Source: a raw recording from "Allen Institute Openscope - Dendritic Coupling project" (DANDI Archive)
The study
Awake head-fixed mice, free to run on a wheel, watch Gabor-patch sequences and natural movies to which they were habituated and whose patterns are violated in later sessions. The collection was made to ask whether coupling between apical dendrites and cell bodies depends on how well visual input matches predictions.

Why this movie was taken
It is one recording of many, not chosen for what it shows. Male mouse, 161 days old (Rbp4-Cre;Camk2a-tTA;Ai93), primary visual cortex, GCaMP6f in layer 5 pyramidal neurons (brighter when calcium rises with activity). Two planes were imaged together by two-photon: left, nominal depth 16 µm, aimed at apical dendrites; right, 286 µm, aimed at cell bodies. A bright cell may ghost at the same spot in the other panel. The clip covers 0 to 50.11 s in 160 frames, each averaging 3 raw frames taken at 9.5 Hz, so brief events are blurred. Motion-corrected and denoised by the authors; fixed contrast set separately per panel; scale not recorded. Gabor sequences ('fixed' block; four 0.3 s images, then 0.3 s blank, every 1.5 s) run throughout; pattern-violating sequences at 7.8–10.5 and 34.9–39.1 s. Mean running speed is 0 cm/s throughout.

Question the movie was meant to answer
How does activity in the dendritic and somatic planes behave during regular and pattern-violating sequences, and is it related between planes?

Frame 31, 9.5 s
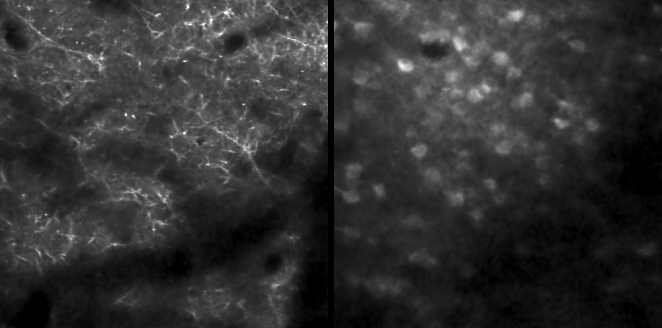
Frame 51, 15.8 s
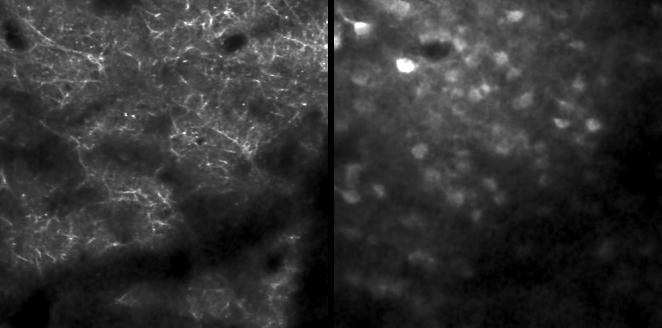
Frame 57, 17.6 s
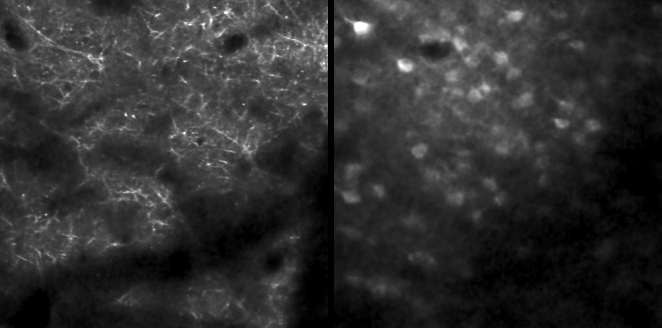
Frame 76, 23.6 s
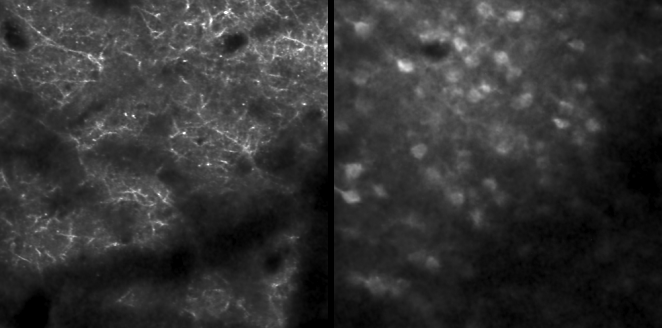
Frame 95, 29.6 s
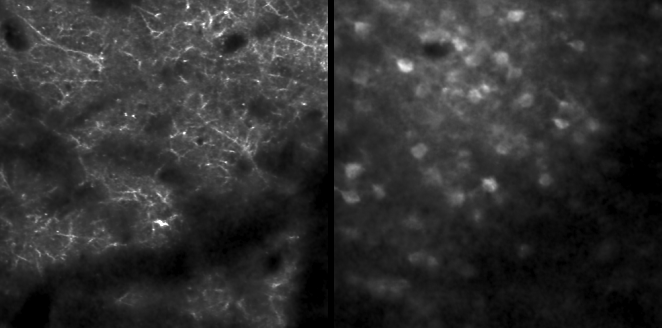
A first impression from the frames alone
A dendrite and a laterally offset soma repeat together, a candidate pair within one neuron. Seen: at 11.3 s the segment flares strongly and an isolated soma lights in an otherwise dark region. Both are weaker at 9.8 s, and the soma is faintly visible again near 32.8 s. The notes time all three shared onsets at 9.8, 11.0 and 32.1 s. The different lateral positions exclude a ghost. Inference: a sparse soma sharing all its onsets with one dendrite is stronger evidence than a single coincidence. The offset would need an oblique trunk or a wide tuft, and common input remains possible.

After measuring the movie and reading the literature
Dendrite and distant cell body fire together thrice
In 50 seconds of one mouse recording, two dendrite pieces near the brain surface and one cell body far below and to the side all brightened at the same three moments and at no others, as parts of one slanting nerve cell would, though no connecting branch could be traced.

What could not be tested comes first: no z-stack follows the trunk, and this clip is 480 of 37,456 raw frames. The pairing therefore rests on three events and on geometry.

Seen. A V-shaped dendrite and a lone soma, 116 pixels apart sideways, share 3 of 3 large transients in 50 s, peaking in the same frames (9.8, 11.3 and 32.5 s). Correlation is 0.94; no circular shift exceeds 0.47; omitting 8-15 s does not lower it. Removing the neighbouring tuft and field average leaves 0.94. Mirror positions are flat, so this is no ghost. A curved segment not noted before has the same three events. Both dendrites and the soma peak highest at 11.3 s, but V and soma rank the two smaller events oppositely.

The moments are not private. Another cell rises at 9.8 and 32.5 s, though it peaks at 10.7 s and fires at 3.2 s without this group.

Geometry helps. Co-activity between planes peaks at zero displacement (ghosts) and again up and left, near (-72,-88), close to this pair's (-87,-76). The second peak survives erasing this soma (z 10.5, null maximum 4.5) and has counterparts in 5 of 5 other movies, clearly separate and dominant off zero in 4. Cell by cell the support is only moderate: 26 of 57 well-partnered somata point up-left, against 10 of 48 in time-shifted controls, and just 2 of 4 in this movie. The soma's process leaves toward that side.

Against. At 156 days the re-identified soma fired once without response at the registered branches. At 160 days small signals in the branch masks had no clear soma event. Neither plane shows these branches recognisably, so these neither repeat nor refute the pairing.

Inferred. V, curve and soma belong to one neuron (about 80%). Tilted trunks would explain the common offset; a lateral offset between scan planes would look the same.

Data handling. Averaging three frames means timing is known to 0.32 s. Separate processing of the planes should not create shared events. Clipping affects 17% of V pixels at 11.3 s and none of the soma.

Context. PMC6974354 reports strong soma-to-tuft coupling in reconstructed V1 layer 5 neurons, with about 40% of somatic events lost before the distal tuft. The project's predecessor asked for simultaneous multiplane data; the record gives no result. What remains new is one candidate pair and an offset useful for matching tufts to somata in this dataset. Nothing follows about pattern violations: one of the three events falls within a violating block.

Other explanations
1. Different neurons with common input or a population event, about 17%. For: another cell joins 2 of the 3 events, soma (178,72) joins 1, and a soma event on another day lacks the dendrites. Against: no other component printed matches all three at r > 0.9; partial r 0.94; the offset agrees with other co-active pairs.
2. Crosstalk ghost, under 1%: positions differ, mirror positions flat.
3. Motion, focus, display or processing artefact, under 1%: events are local and differ from the neighbouring tuft by two frames; planes come from separate files. Averaging three raw frames (0.32 s) limits 'simultaneous' to that bin and could hide a lag, but cannot create the shared events.
4. V and curve form one neuron whose soma is another, unseen cell, about 2%. Not excluded without a z-stack.

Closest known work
PMC6974354 (opened), the nearest. Same: awake mouse V1, layer 5, near-simultaneous two-plane imaging; tuft branches of one neuron correlate (mean r = 0.92), peak amplitudes correlate between trunk and tuft (0.92) and soma and trunk (0.74), nearly all tuft events appear at the soma, and about 40% of somatic events do not reach the distal tuft. That last result would also permit a soma event without tuft signal, as at 156 days here. Differs: sparse labelling, reconstructed neurons, planes 170 µm apart; here dense labelling, nominally 270 µm, pairing by activity only. Captions of its Figures 1 and 2 show this kind of result. Left as new: one activity-matched pair and a common lateral offset in this dataset.
PMC10860604 (opened): same stimulus family, no same-neuron pairs; cites Beaulieu-Laroche 2019 for strong coupling (not found, not opened).
PMC10192216 (opened): related dataset; notes segments of one neuron may be split and highly correlated ones could be merged.
PMC13537764 (passages only): frontal tufts and somata; no soma-tuft pairing in the passages read.

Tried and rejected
Ghost (mirror positions flat). Population-mean or neighbour-tuft explanation. My earlier statement that event sizes match in rank: withdrawn for V, true for the curve. My earlier use of (-40,-4) as an offset in one other mouse: it sits on the flank of a near-zero peak and is replaced by the separate maximum (-56,-40). Quadrant version of the displacement test: UL alone clearly positive in the main movie, but all quadrants positive in the two other same-mouse movies. Cell-by-cell partner directions: only moderate support, and many best partners are implausibly far away. Seeding from the soma in other same-mouse movies gave noise or drift; no V or curve at 42.9 s. Single-event matches were not counted as pairs. One registration call failed and was replaced by a direct search.

